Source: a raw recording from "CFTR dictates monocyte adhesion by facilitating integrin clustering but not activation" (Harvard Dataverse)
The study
The authors ask how the chloride channel CFTR affects monocyte adhesion and integrins, a question relevant to cystic fibrosis. Flow-chamber recordings were made on three days, with or without the chemokine CCL2 and with 0, 10 or 50 µM CFTR inhibitor, to compare cell behaviour under flow across conditions.

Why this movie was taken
It is one of several fields from 8 September 2022, with CCL2 and 10 µM CFTR inhibitor (compound and timing not recorded). 'Adherence' names the assay, not each cell's behaviour. The paper describes a chamber coated with P-selectin and ICAM-1. Monocyte source is not recorded for this assay; other folders use human blood monocytes. Single transmitted-light view with DIC-like relief; no fluorescence, so integrins cannot be seen. Dark bands at top or bottom appear to be channel walls. Flow is right to left (inferred). 512 x 512 px, about 0.97 µm per pixel (inferred). All 30 raw frames, 0.1 s apart (inferred), 0 to 2.9 s, unregistered. Nothing is recorded as added during filming. Shear stress and time since flow began are unknown; cell density varies between fields.

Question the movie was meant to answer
Over about 3 s of flow, how do individual monocytes behave on the coated surface with CCL2 and 10 µM CFTR inhibitor?

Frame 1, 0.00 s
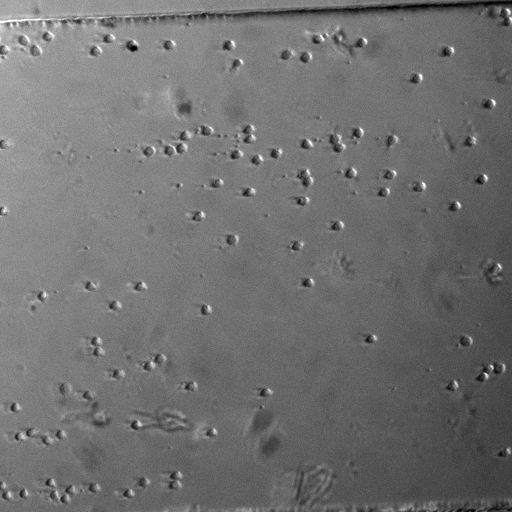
Monocytes sit in a flow chamber on a surface that, according to the paper, presents P-selectin and ICAM-1, mimicking an inflamed vessel wall. In work on leukocytes generally, PSGL-1 on microvilli forms fast, short-lived bonds with P-selectin, so a cell tethers and rolls. Chemokine signalling, here CCL2 through its receptor CCR2, then recruits talin-1 and kindlin-3 to activate β2 integrins (described in neutrophils, PMC9564206), which grip ICAM-1 and stop the cell, sometimes within a second. Adhesion also needs the integrins to cluster: monocytes lacking CFTR are reported to activate β2 integrins normally but cluster them poorly, and so adhere less well (PMC13685610). The question is how individual cells behave with CCL2 and 10 µM inhibitor.

At the start, many monocytes lie at or near the coated surface, mostly sharply focused in one plane, singly or in pairs and loose groups. They are compact and nearly round, roughly 12 µm across, with no broad spreading or clear crawling shape, which fits rolling or recently arrested cells alike. Many carry a faint fringe on their downstream side, possibly thin membrane, though relief optics could contribute. One softer, blurred cell in the lower half probably sits slightly off the surface. A single frame cannot separate rolling from arrest; displacement over the next 3 s will.

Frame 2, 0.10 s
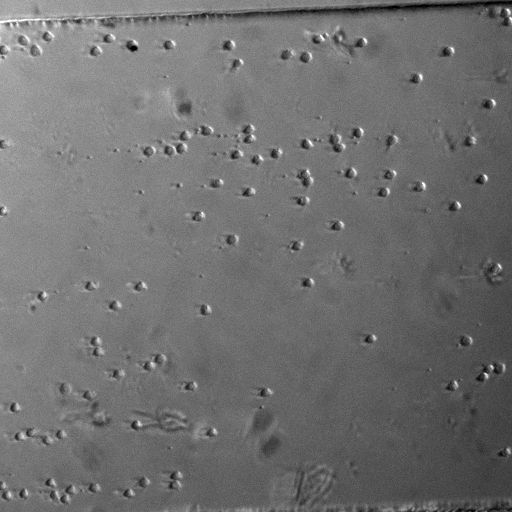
Most of these monocytes are held at the surface rather than carried by the stream. Over 0.1 s nearly all keep their positions and spacing to within about 0.1 µm, including most pairs and groups. A free cell near the wall at typical venular shear would move tens of micrometres in that time, though shear here is unknown. The softer cell also stays put, so it is probably attached too, despite its different focus.

Six cells, including both members of one stacked pair, have slipped about 0.3–0.6 µm downstream while neighbours stayed still. That could be slow rolling, with P-selectin bonds breaking at the rear as new ones form ahead, or weak contact in a slow stream; a step this small needs confirming. The stationary cells could be held by activated β2 integrin on ICAM-1, or merely paused on selectin bonds. One interval cannot tell these apart, nor isolate any effect of the CFTR inhibitor.

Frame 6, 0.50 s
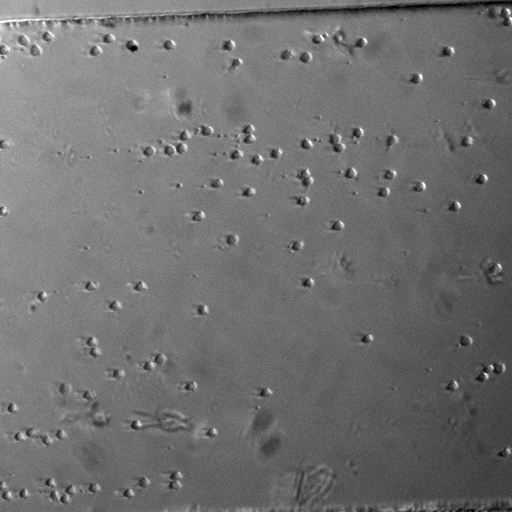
A minority of monocytes creeps downstream and speeds up together while most neighbours stay anchored. Both cells of the stacked pair, a lone cell upstream of it, one at the downstream edge, one well upstream and one in the upper upstream part of the field each advance about 2.5–4 µm over 0.4 s. Their pace rises from about 5 to about 10 µm/s in step with one another, and two small particles accelerate with them. Cells hundreds of micrometres apart do not share bonds, so a strengthening stream probably drives the change. Selectin-supported rolling could still underlie the motion, with trailing bonds failing as new ones form ahead, but sliding or weakly held drift is equally possible because rotation cannot be resolved. A further upper monocyte with an oblique downstream process moves under 1 µm, so it is held back more.

The particles drift the same way as the cells, supporting the inferred flow direction. The still cells share this stream, so their contacts resist it, possibly through β2 integrin on ICAM-1, though a longer selectin pause would do. Without the other conditions, this mix cannot be credited to CCL2 or the CFTR inhibitor.

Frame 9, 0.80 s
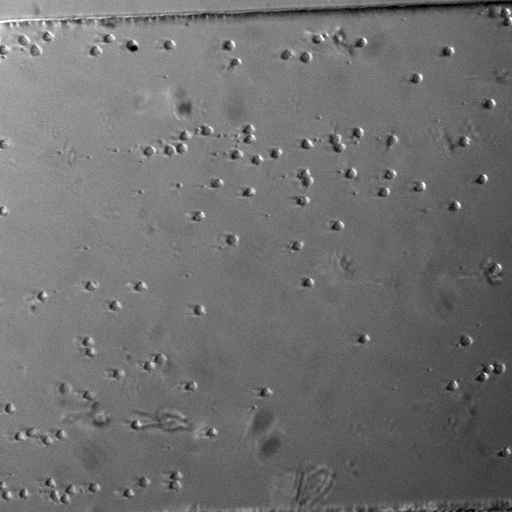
The mobile monocytes reach their fastest pace together, near 0.7 s, and then begin to slow together. The stacked pair, the lone cell upstream of it, the well-upstream cell and the one at the downstream edge each advance about 2.5–4.5 µm over 0.3 s, roughly 9–15 µm/s, and the upper upstream cell about the same as the slowest of them. A surge shared by separate cells points to the stream, which pushes them all, rather than to chance breaking of a few selectin bonds in each. Movement continues without a visible jump or stop.

One small particle drifts about 7 µm, roughly 23 µm/s, outpacing every creeping cell, but another advances only about 3 µm, like the cells. The faster one probably rides higher above the surface, so the difference does not show that bonds are braking the cells.

Their anchored neighbours have not released, and no moving cell has clearly arrested. Chemokine-driven integrin arrest is thus not caught happening here; integrins may already hold the stationary cells.

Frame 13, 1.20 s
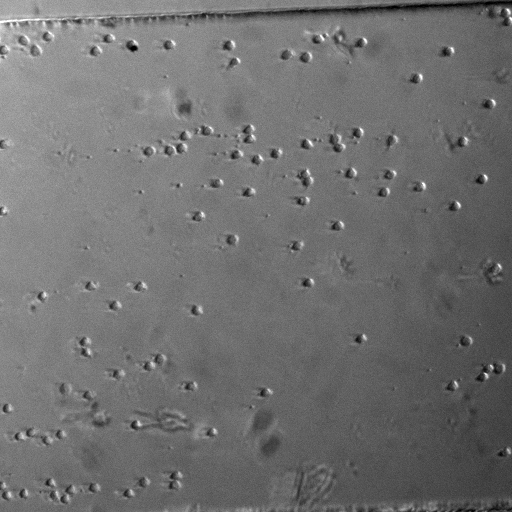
The mobile monocytes slow together and then pick up again without arresting or breaking free. Over 0.4 s the upper cell of the pair, the lone cell upstream of it, the edge cell and the well-upstream cell each advance about 2–3 µm, the lower paired cell about 4 µm and the upper upstream cell about 1.5 µm. Most dip to about 5–6 µm/s near 1.0 s, half their earlier peak. Rolling speed can fluctuate as individual selectin bonds form and fail, but such chance would not synchronise separate cells. Both drifting particles dip as well, one averaging about 15 µm/s, so an unsteady stream is the likelier cause.

In the pair, the lower cell gains about 1 µm on the upper one, an early sign that they are not moving as a rigid unit.

Most neighbours remain anchored through these changes, with no visible spreading. Their adhesion therefore tolerates the swings in drag seen so far, whether through β2 integrin on ICAM-1 or long-lived selectin bonds, though the drag itself may be small.

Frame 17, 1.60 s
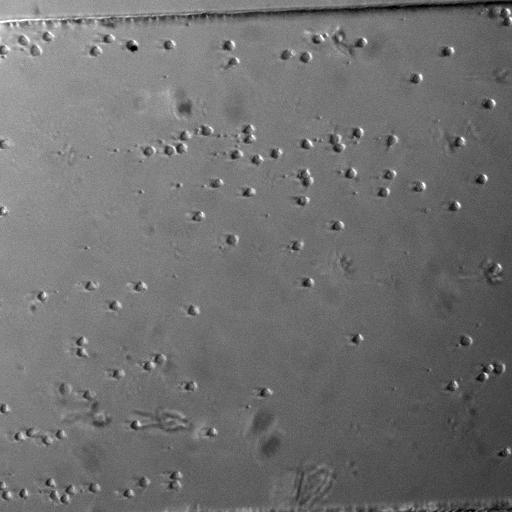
The mobile monocytes speed up modestly and then ease again, still in step, while staying at the surface. The upper paired cell, the lone cell upstream of it, the well-upstream cell, the upper upstream cell and the edge cell each move about 2.5–3.5 µm downstream over 0.4 s, roughly 7–8 µm/s. Their similar pace, with a shared rise near 1.4 s, fits common drag from a fluctuating stream; renewed PSGL-1–P-selectin bonds may oppose it but are not needed to explain the timing.

The lower paired monocyte moves about 4.5 µm, over 1 µm more than its partner. Having started slightly upstream, it has now drawn level, so the two cells are not a rigid unit. Each may have its own contacts with the surface, or a loosely joined pair may be pivoting.

The upper monocyte with the oblique process advances only about 1 µm, its process travelling with it, so it is held more firmly or experiences less drag. Most neighbours hold position without visible spreading, and no cell switches from creeping to firm adhesion, so the integrin step itself remains unobserved.

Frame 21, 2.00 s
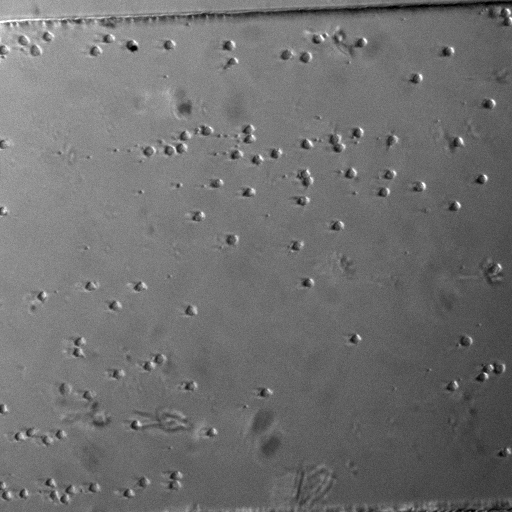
Every steadily creeping monocyte almost halts at the same moment, between 1.9 and 2.0 s, when none moves more than about 0.3 µm in 0.1 s; the two clearest drifting particles check with them. Simultaneous integrin arrest in scattered cells would not stop particles too, so the stream has probably faltered.

Over the whole 0.4 s, the upper paired cell, the lone cell upstream of it, the well-upstream cell, the upper upstream cell and the edge cell each advance only about 1.5–2 µm. The lower paired cell advances about 3.3 µm and passes its partner, so the pair shifts from side by side to slightly staggered. This favours separate contacts for each cell, perhaps its own set of PSGL-1–P-selectin bonds, although a loosely joined pair could also pivot and unequal drag could contribute.

Most other monocytes stay anchored and compact without visible spreading. Slow creeping and stable holding continue side by side, with no clear switch between them.

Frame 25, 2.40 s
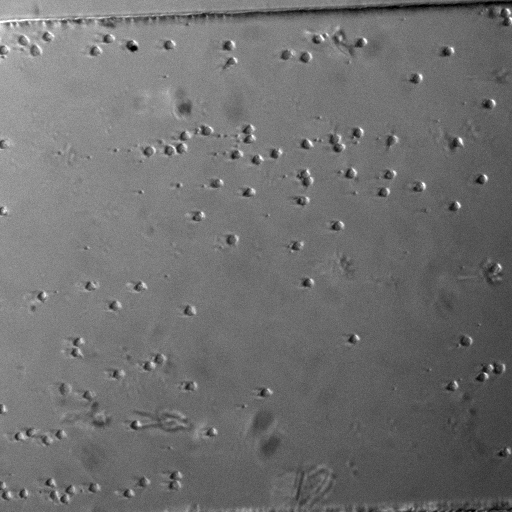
The mobile monocytes creep slowly after their shared near-halt, pushed by what is probably a weaker stream. Both cells of the stacked pair, the lone cell upstream of them, the well-upstream cell and the edge cell each advance only about 1–1.6 µm in 0.4 s, roughly 3–4 µm/s.

Strengthening bonds, perhaps with some β2 integrin engaging ICAM-1, could brake individual cells. However, two drifting particles have slowed too, to about 8 and 4 µm/s, and a shared slowing fits falling flow better than simultaneous integrin activation.

The upper upstream monocyte slows beyond the rest, advancing only about 0.4 µm, or 1 µm/s. It has reached a faint, blurred structure just downstream and its outline has become more pointed, so an obstacle could be holding it; new adhesive bonds could do the same, and this view cannot choose. Conversely, the upper cell with the oblique process keeps its earlier pace of about 2 µm/s.

Most other monocytes hold position without visible spreading. With a weaker stream the load on them is lower, so selectin bonds or weak contact could be enough to hold some of them.

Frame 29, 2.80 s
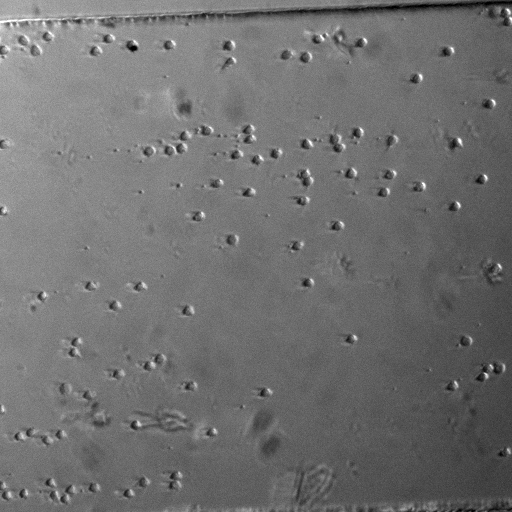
Most mobile monocytes recover a little speed but stay slow, so their shared near-halt was not an arrest. The lower paired cell and the well-upstream cell advance about 2.5 µm in 0.4 s, the upper paired cell about 2 µm, and the lone and edge cells about 1.5 µm, roughly 4–7 µm/s overall. The pair stays slightly staggered. A particle upstream of them drifts about 3.5 µm, near 9 µm/s, still about half its earlier speed, which remains compatible with weaker flow.

The upper upstream monocyte barely joins this recovery, moving about 0.7 µm against the blurred structure. It comes closest to stopping, but an obstacle explains this as well as integrin engagement would.

The paired cells have now travelled about 19 and 24 µm, more than a cell diameter; whether they roll on PSGL-1–P-selectin bonds, slide or drift with weak contact is unresolved. Most neighbours have held position and stayed compact, consistent with integrin–ICAM-1 adhesion but not proof of it. Under CCL2 and CFTR inhibitor, this field shows mostly stable attachment beside slow creeping; the inhibitor's contribution requires the other conditions.

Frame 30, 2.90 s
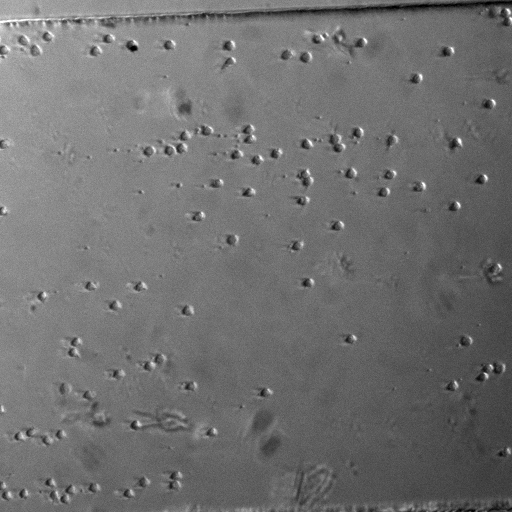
The monocytes do not visibly change state in this last 0.1 s. Both paired cells, the lone cell upstream of them, the well-upstream cell and the edge cell shift downstream by about 0.4–0.7 µm, too little for a reliable speed but in keeping with their ongoing creep. The upper upstream cell moves less than 0.2 µm and remains nearly stopped at the blurred structure. Anchored neighbours hold position and stay compact, and no cell detaches. The particle upstream of the pair drifts a little over 1 µm the same way, so some flow persists near the surface, at a strength these frames cannot give.

The recording therefore ends with the two behaviours still side by side: a few cells creeping in step with the stream, with or without short-lived PSGL-1–P-selectin bonds, and a majority held by more durable contacts, possibly β2 integrin on ICAM-1. If CCL2 triggered arrest in the held cells, it happened before filming. Whether CFTR inhibition altered that balance needs the uninhibited fields.

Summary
In the usual model of monocyte capture, P-selectin bonds slow the cell, then chemokine-activated integrins grip ICAM-1 and stop it. From 0 to 2.9 s, most of roughly 90 monocytes stay in place, compact and without visible spreading. Seven creep downstream: the pair, the lone cell upstream of it, the well-upstream cell, one at the downstream edge and two in the upper half. The pair, lone and well-upstream cells cover about 18–25 µm, averaging 8–10 µm/s to 1.6 s and 4–6 µm/s afterwards.

They speed up and slow down together: fastest near 0.7 s, slower near 1.0 s, a second rise near 1.4 s, an almost complete halt between 1.9 and 2.0 s, then slow creep. Two clear particles follow this timing, falling from about 16 to 10 and from 8 to 5 µm/s, so an unsteady, weakening stream probably sets the rhythm. The creeping cells may be rolling, sliding or drifting with weak contact. One upper cell slows further, to 1–2 µm/s, on reaching a blurred structure; no cell shows a clear integrin-type arrest, and no held cell is swept away.

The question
The movie answers this partly. With CCL2 and 10 µM inhibitor, more than nine in ten monocytes hold position for 2.9 s and a small minority creeps, as comparing 0.00 with 2.90 s shows. Comparing 0.00, 0.70, 1.00, 1.40, 1.90, 2.00 and 2.90 s shows the shared speed changes. The movie does not show what holds the stationary cells: β2 integrin, longer-lived selectin bonds, or simple settling with weak contact could each suffice if flow is low. Monocytes lacking CFTR are reported to activate β2 integrins normally but cluster them poorly (PMC13685610), and neither step is visible here. In one vehicle field from the same day, about 30 of 90 tracked objects, mostly cells, creep more than 1 µm, against about seven cells here. That is the direction expected if CCL2 strengthens adhesion, but single fields differing in treatment and perhaps in flow cannot test CCL2 or CFTR. Matched fields at measured shear are needed.

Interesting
1. Creeping monocytes hundreds of micrometres apart change speed in step with one another and with particles. Another field with the same treatment also shows synchrony, with different timing, whereas creeping cells in the vehicle field do not keep step. Pump-driven flow could set the pace here, and bonds could dominate there. I am confident of the synchrony, less of its cause; uneven frame spacing is unlikely to explain it all, because one creeping cell does not share the late slowing. Tracer beads, logged pump pressure and a P-selectin-blocking antibody would separate drift from rolling.

2. One upper monocyte with an oblique downstream process barely moves for 0.3 s, then creeps about 7 µm in all, at 2–3 µm/s, without sharing the late slowing; the process travels with it and does not clearly lengthen. Patrolling monocytes crawl at roughly 10–40 µm/min (PMC5742122), several times slower, so passive pulling by flow is likelier than crawling. It may be losing bonds gradually. Confidence is low to moderate. A membrane dye at high magnification and a flow stop would test this.

3. In the pair, the lower cell starts slightly upstream, draws level near 1.6 s and ends slightly downstream of its partner, a relative shift of about 4–5 µm. This could reflect independent bonds, a pivoting doublet or unequal drag. I am fairly sure of the shift, not its cause. Labelling the cells differently and tracking surface marks for rotation would help.

